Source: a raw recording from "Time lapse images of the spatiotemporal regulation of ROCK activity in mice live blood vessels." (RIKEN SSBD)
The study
Subcutaneous arterioles of living mice were imaged by two-photon microscopy before and after focal laser ablation, used as a model of vasospasm. Mice carried a FRET biosensor for ROCK, ERK or PKA, or a calcium sensor in smooth muscle; some received fasudil, hexamethonium, atropine or PBS.

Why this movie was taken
It is one of several recordings with the ROCK sensor in mice given fasudil, a ROCK inhibitor (presumably before recording; dose unknown), alongside control and other drug groups. Top: total sensor fluorescence (structure only). Bottom: FRET/CFP ratio relative to baseline, blue 0.8, green 1.05, red 1.3 (higher = more ROCK activity); grey where a detector saturated. One optical plane, 145 x 36 µm, 37 frames 5.01 s apart, 0-181 s. Frames 1-10 are baseline; frames 11-12 are black. Ablation fell in this pause and was not filmed; imaging resumes at frame 13 (60 s). The saved target, presumably the ablation site, is 49% across, 32% down. The sensor is not specific to smooth muscle. The ratio is uncalibrated, unreliable in burned tissue and flowing blood, and sensitive to focus shifts; motion is uncorrected.
Question the movie was meant to answer (inferred): with fasudil, do vessel shape and the ROCK sensor ratio differ before and after ablation, and if so where and when?

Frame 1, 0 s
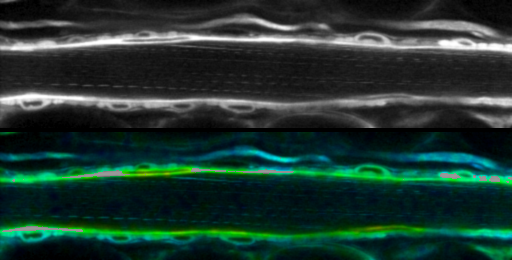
This is a living subcutaneous arteriole cut lengthwise, a vessel that sets local blood flow by changing its bore. A continuous thin inner layer, probably mostly endothelium, lines a lumen about 12-13 µm wide at the two ends of the segment and up to 17 µm near its middle. Outside it, the small blobs and rings with dark centres are probably smooth muscle cells that wrap the vessel and are cut across, some through nuclei that exclude the sensor. Elongated connective-tissue cells lie further out, and the large rounded outlines are probably fat cells.

In smooth muscle generally, calcium drives myosin phosphorylation and contraction, while ROCK sustains it by inhibiting myosin phosphatase. Fasudil blocks ROCK, so the experiment asks whether laser injury to the wall can still raise the sensor ratio and narrow the vessel.

For now the arteriole is open and perfused: its walls run nearly parallel with no focal constriction, and broken streaks along the lumen fit moving blood cells. The inner layer reads near or slightly above 1.05, with a few higher stretches, and many outer cells read lower. Because the ratio is scaled to baseline and uncalibrated, these differences cannot show how fully fasudil has inhibited ROCK, and the saturated stretches of lining give no reading.

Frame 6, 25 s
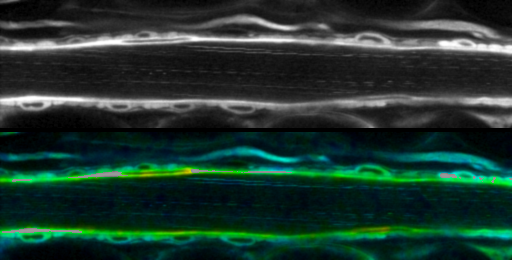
The arteriole is holding a steady bore. The two walls keep their spacing and contour through this baseline stretch, and the smooth muscle profiles neither thicken nor bulge into the lumen. Arterioles in other settings often show vasomotion, rhythmic narrowing and widening over roughly 5-20 s, but none is visible here. Smooth muscle force is therefore probably balanced against blood pressure. Fasudil may have lowered that tone, but a steady diameter alone cannot show it.

Blood keeps flowing: the streaks in the lumen form a new pattern in every frame, as expected if different blood cells pass each time.

The ROCK sensor shows no sustained change in any layer. The lining still reads higher than most outer cells, and its small shifts are no larger than frame-to-frame flicker. This quiet baseline means that a later local narrowing or ratio change beyond this flicker would stand out, provided focus holds.

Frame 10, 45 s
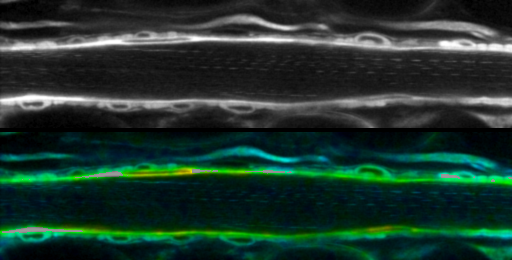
The arteriole did not visibly change, so it goes into the ablation in a steady state. Both walls keep their contours and spacing, and individual smooth muscle profiles keep their shape and place. That stability now spans the whole baseline, about 45 s, long enough to make fast vasomotion unlikely, though a slower rhythm could be missed. Fresh streak patterns in the lumen show blood still flowing right up to the pause.

ROCK sensor readings also hold: the lining stays higher than most outer cells, and the slight shifts in the outer connective-tissue cells are no larger than flicker. The presumed target lies on the wall midway along this segment, at or very near the lining, where neither bulging nor a progressive ratio rise precedes the injury. Saturation hides part of that lining, however, so the smooth muscle and the unsaturated lining on either side will give the more trustworthy comparison after ablation.

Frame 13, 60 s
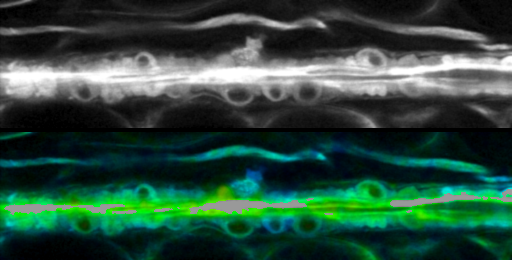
The arteriole has gone into spasm: within the roughly 15 s unfilmed pause, almost the whole segment constricted, not just the injured spot. The lumen has collapsed to narrow slits, widest at one end, and no moving blood streaks can be made out, so flow has probably fallen sharply. The wall's outer width has also shrunk by about 40%, from 20-24 µm to 12-14 µm, while the smooth muscle layer has thickened and its flattened nuclei have become round. The lining is squeezed into lengthwise folds. A focus shift could exaggerate the closure, but would not easily explain all these changes together.

Ragged material beside the wall at the target is probably damaged tissue; its low ratio is unreliable.

Fasudil therefore did not prevent constriction. Calcium-driven myosin activation, probably spread by electrical or chemical signals between cells, could suffice, though inhibition may be incomplete. The outer smooth muscle reads about 0.95-0.98, no higher than at baseline, although it is strongly contracted; the higher stretches lie mainly along the squeezed lining, much of which is saturated. The spasm is thus not accompanied by a measurable ROCK sensor rise in muscle at this moment.

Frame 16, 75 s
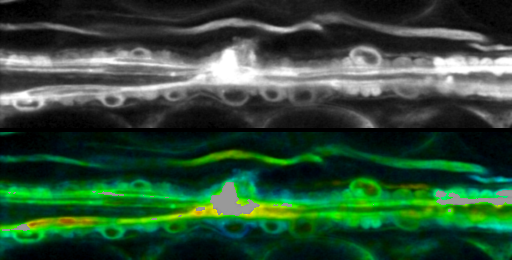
The spasm is now releasing on one side of the injury. Between 70 and 75 s a lumen about 5 µm wide reopens there, still narrower than at baseline and tapering toward the target, while the other side stays pinched to slits. The wall widens, its smooth muscle layer thins and a rounded nucleus flattens again, so this is probably real relaxation, with blood pressure stretching the wall, rather than only a focus change. Fasudil could weaken sustained contraction, but without controls this recording cannot show that. Restored flow is not evident.

At the injured wall, a dense mass appeared by 65 s and then persisted. It may be a platelet plug or damaged tissue; the sensor cannot distinguish them.

The connective-tissue cell over the target shows a stepwise ratio rise, from about 0.94 at 60 s to 1.09, without saturating or moving much. Other connective-tissue cells in view climb by 0.06-0.1, and muscle away from the injury begins to rise by a few hundredths, so the response is strongest at the injury but not confined to it. The muscle opposite the target has instead dipped. The high stretch along the reopened wall arrives together with its displacement, so it is weaker evidence for ROCK activation.

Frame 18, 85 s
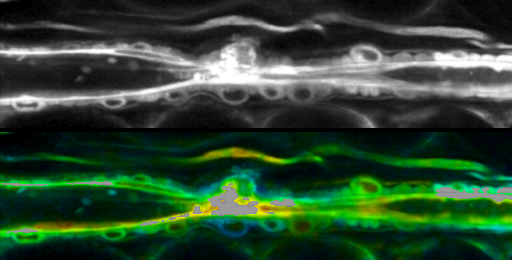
The spasm is retreating toward the injury from both sides. The side that reopened first regains a lumen about 11 µm wide, over four fifths of its baseline bore, mostly between 75 and 80 s; its lining unfolds and its smooth muscle nuclei flatten further. The other side opens later, to about 5 µm at its far end by 85 s. Roughly 65 µm around the target stays pinched, so contraction now looks more local, probably held by the injury's own signals, while more distant muscle relaxes and pressure refills it.

Blood cells have entered the wider side, but as separate, compact shapes rather than the baseline streaks. They are probably moving slowly because the narrowed or plugged neck blocks outflow. The mass at the target turns granular, with small beads at the neck, which would fit platelets gathering but also debris.

The connective-tissue cell over the target keeps climbing in ROCK sensor ratio, to about 1.15, without shifting position, strengthening the case for a real response. Smooth muscle away from the injury is climbing too, on the opening and the still-pinched side alike, from about 0.96 to mostly 1.0-1.07. The sensor therefore rises while muscle relaxes, the reverse of what a ROCK-held spasm would predict.

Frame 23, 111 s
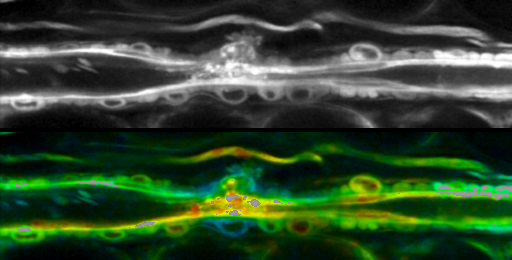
The spasm is now local and slow to release. The side that opened first keeps a near-steady bore and the later-opening side widens by only about 1 µm, while the muscle between the injury and that side relaxes slightly, leaving a fine slit along part of the neck by 106-111 s. The neck at the target stays narrow and crowded with material, so contraction and obstruction may both be limiting flow. Blood cells on the wider side still appear separate, and several short oblique streaks at 111 s show motion there but not flow through the neck.

The mass dims and breaks into grains, with beads crowding its lumen-facing edge from about 96-101 s. Platelets arriving while damaged cells lose sensor would fit, though slight focus change or bleaching could contribute. Its newly unsaturated parts read high, but this is unreliable in burned tissue.

The connective-tissue cell over the target levels off near 1.18. The ROCK sensor has also risen across much of the wall: smooth muscle on both sides of the injury now mostly reads 1.04-1.11, against about 0.97 at baseline, and distant connective-tissue cells reach 1.03-1.11. The muscle profile opposite the target is the exception, slightly below its own baseline despite the persistent narrowing. A high ratio therefore does not mark contracted muscle; with fasudil present, the broad rise could mean incomplete inhibition, another kinase or a change in the cells' interior.

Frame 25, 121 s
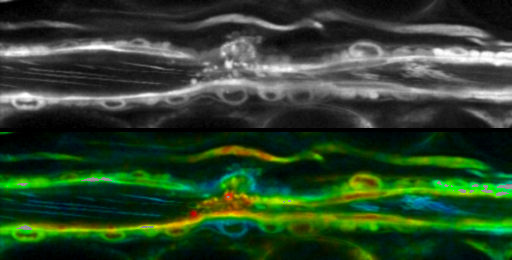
Blood flow has probably broken back through the injured neck. On the wider side, blood cells still pass as separate, short shapes at 116 s, but by 121 s they are long streaks running nearly along the vessel, as at baseline, which fits much faster movement. At 116 s faint streaks appear just beyond the target, and by 121 s a dense plume of them fills the later-opening side. Resistance at the neck seems to have fallen, though the streaks do not prove flow direction.

Two changes could lower it. The muscle beside the injury relaxes, and the fine slit opens into a tapering lumen several micrometres wide. The granular mass also loosens, mostly between 111 and 116 s, leaving beads around a still-narrow neck; blood may be washing away weakly held platelets or debris, although a focus shift could contribute.

ROCK sensor readings change little: the connective-tissue cell over the target stays high and the muscle opposite stays low. Reopening therefore occurs without a clear wall-wide fall in ratio.

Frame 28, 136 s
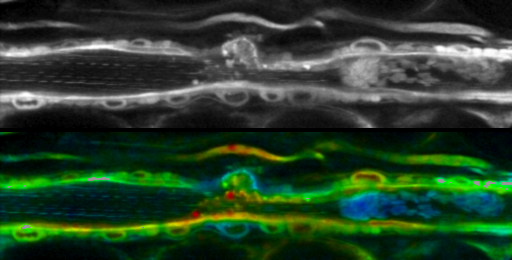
The neck has opened into a continuous channel, and clumped material now appears on the far side of it. By 136 s the muscle between the injury and the later-opening side has relaxed further: that side is roughly 10 µm wide, and a smooth muscle profile on its wall has flattened as the wall stretches. Fewer beads cross the neck, and short streaks run through it. The wider side carries finer, nearly axial dashes by 136 s, so blood is probably moving faster there.

On the later-opening side, streaks at 126 s give way to separate granular patches at 131 s and a lumen-filling cluster by 136 s. Platelet-rich emboli shed from the injury would fit, as would slowed or packed blood cells; clear texture suggests slow movement, but two frames cannot distinguish passage from jamming. Their low ratio is not dependable.

ROCK sensor readings show no comparable shift: the connective-tissue cell stays high and the muscle opposite the target stays low, so relaxation again proceeds without a wall-wide fall.

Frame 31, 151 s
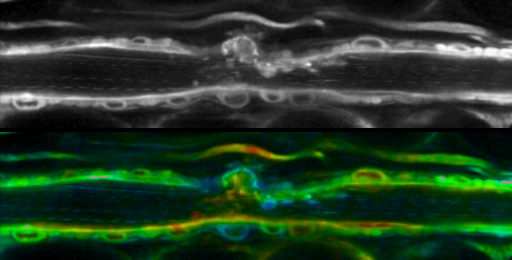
The clumped material beyond the neck has largely cleared, restoring a continuous stream past the injury. The cluster that filled the later-opening lumen at 136 s lies near the same place at 141 s, but against the injured-side wall, with streaks passing beside it. It shrinks further by 146 s, and by 151 s only a small clump at the neck and a ragged strip along that wall remain.

Lingering for seconds beside fast flow favours material held at the wall, or repeatedly replaced there, over free passage of one embolus. A loose platelet aggregate anchored at the injury and eroded by shear would fit, but the sensor cannot identify it, and its low ratio is unreliable.

The muscle is still relaxing slowly: the vessel widens by up to about 1 µm on both sides and around the neck. That is small beside the change in lumen contents, so better flow probably reflects clearance more than dilation. The connective-tissue cell remains high in ROCK sensor ratio, the muscle opposite stays low, and the raised ratio elsewhere in the wall holds steady as the material clears.

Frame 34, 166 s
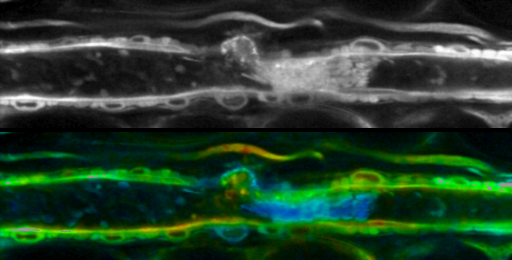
The arteriole is now being blocked from inside: the clump at the injury has regrown into a plug filling the lumen of the later-opening side. By 156 s a granular mass spreads from the injured wall almost to the opposite lining. It lengthens away from the neck through 161 s, and by 166 s it is about 35 µm long and packed wall to wall. Streaks persist on both sides at 161 s, but by 166 s the blood cells there are compact shapes, so flow has nearly stalled.

Clearance followed by rapid regrowth at the same place favours a wall-anchored platelet thrombus, probably extending downstream, though trapped blood cells may contribute.

The wall has not gone back into spasm: it keeps its width on the wider side and beside the plug, where muscle profiles look flatter, and narrows by only about 1 µm beyond the plug, as falling downstream pressure would allow. The connective-tissue cell stays high and the muscle opposite the target stays low, without a further wall-wide ROCK sensor change. Thus obstruction, not renewed spasm, best explains the flow loss. The plug's low ratio remains unreliable.

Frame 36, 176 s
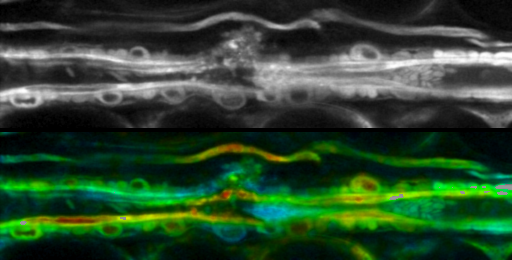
The arteriole has narrowed a second time around its plug. The wall edges inward by 171 s, then tightens abruptly by 176 s: the wider side drops from about 12-13 µm to 8 µm at its far end and to about 3 µm near the neck. The lining folds lengthwise, and smooth muscle nuclei round up on both sides. The speed and extent favour active contraction, perhaps triggered by platelet thromboxane or serotonin. Material has so far been carried from the injury toward the later-opening side, so the wider side is probably upstream, where a plug alone should not lower pressure; but loss of inflow further upstream could let the wall recoil passively. If it is active, fasudil did not prevent this contraction either.

The closing wall apparently squeezes the plug lengthwise, moving its granular front nearly 20 µm away from the injury as closely packed cell-like bodies, while the bead-rimmed mass at the target breaks up. Narrowing now adds to the obstruction.

The lining reads higher near the neck and along part of the wider side, but folding and displacement make ROCK activation uncertain; the outer muscle as a whole reads the same as before. The muscle opposite the target still reads low, and the connective-tissue cell stays high.

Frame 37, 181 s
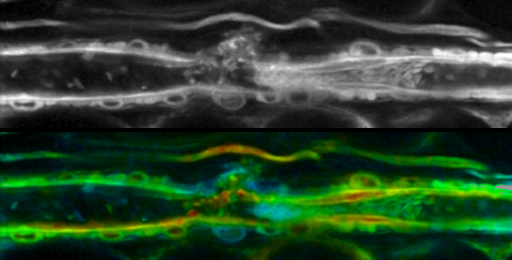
The second narrowing is already reversing on the wider side, but the blockage remains. In 5 s that side regains about 11-12 µm at its far end, and its pinched stretch reopens to several micrometres, tapering at the neck. Its lining unfolds and its smooth muscle nuclei flatten as the wall thins. Such quick reversal fits either a brief contraction that was not sustained or a passing loss of inflow followed by refilling; diameter alone cannot separate them.

Blood cells there are still compact and scattered, so little blood is probably passing. Beyond the neck the wall widens slightly, and the closely packed bodies become a continuous, streaky plug reaching back to the injury, probably platelets with trapped blood cells.

ROCK sensor readings stay high in the connective-tissue cell and the lining beside the plug, moderately raised in most of the muscle, and low in the muscle opposite the target. Under fasudil, then, the vessel narrowed twice. The first spasm began without a rise in muscle ratio and released while that ratio climbed, and the second came and went on the raised plateau. Whether the drug shortened either needs the controls.

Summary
An arteriole sets blood flow by balancing smooth muscle force against blood pressure. Here it held a steady 12-17 µm bore with streaming blood from 0 to 45 s. By 60 s, after the unfilmed ablation, almost the whole segment had constricted: the lumen was slits, the lining folded and muscle nuclei rounded. From 75 to 85 s distant muscle relaxed, probably refilled by pressure, leaving a pinched neck around the injury through 111 s. Fast streaks on both sides by 121 s suggest restored flow as muscle relaxed and granular material loosened. Material beyond the neck accumulated by 136 s, largely cleared by 151 s and regrew into a lumen-filling plug by 166 s, probably a platelet thrombus with trapped blood cells. The wall narrowed again by 176 s, then partly reopened on the wider side by 181 s, while the plug remained. The vessel thus passed from spasm to obstruction, with a second brief narrowing.

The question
Partly. Vessel shape clearly differs: under fasudil the segment closes by 60 s, retreats to a local neck by 85-111 s, is largely open by 151 s and narrows again at 176 s. The ROCK sensor ratio also differs, but out of step with contraction. At 60 s, in full spasm, the muscle reads no higher than baseline. From about 70 to 110 s, as it relaxes, most of the wall on both sides climbs from about 0.97 to 1.04-1.11 and then stays raised; the connective-tissue cell over the target rises most, from 0.92 to 1.18, while the muscle opposite falls slightly. In three other fasudil recordings the vessel away from the injury also reopens largely within about 30 s of imaging resuming, whereas one control and one PBS recording stay mostly closed there for about 40-75 s. That fits fasudil shortening the spasm, but so few vessels, varying injuries and unfilmed pauses cannot prove it. Saturation, focus and the uncalibrated ratio also leave the degree of ROCK inhibition unknown.

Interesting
1. The connective-tissue cell over the target barely differs at 60 s, then its ratio climbs while it stays in place; more distant ones rise less. A cell beside the target in another fasudil recording also rises. Damage signals such as ATP may spread from the injury. I am confident of the rise, but not that it is ROCK, especially under an inhibitor: test a phosphorylation-dead sensor and ATP-receptor blockers.

2. The plug cleared and regrew at one site, and the second narrowing followed the near-stall of flow. A late lumen-filling clump with stalled blood cells also forms in another fasudil recording, without a second narrowing before it ends. A wall-anchored platelet thrombus could release constrictors, or lost inflow could let the wall recoil. The sequence is clear, its cause uncertain: label platelets, deplete them or block thromboxane, and record smooth muscle calcium and flow.

3. The muscle profile opposite the target dips and stays low, while neighbouring muscle rises as it relaxes. Low-reading muscle close to the injury also appears in other recordings, including one given PBS. Injury may lower ROCK activity there, or stress may distort the sensor. Confidence is low to moderate: use volume imaging, a muscle-specific sensor and myosin phosphatase phosphorylation staining.

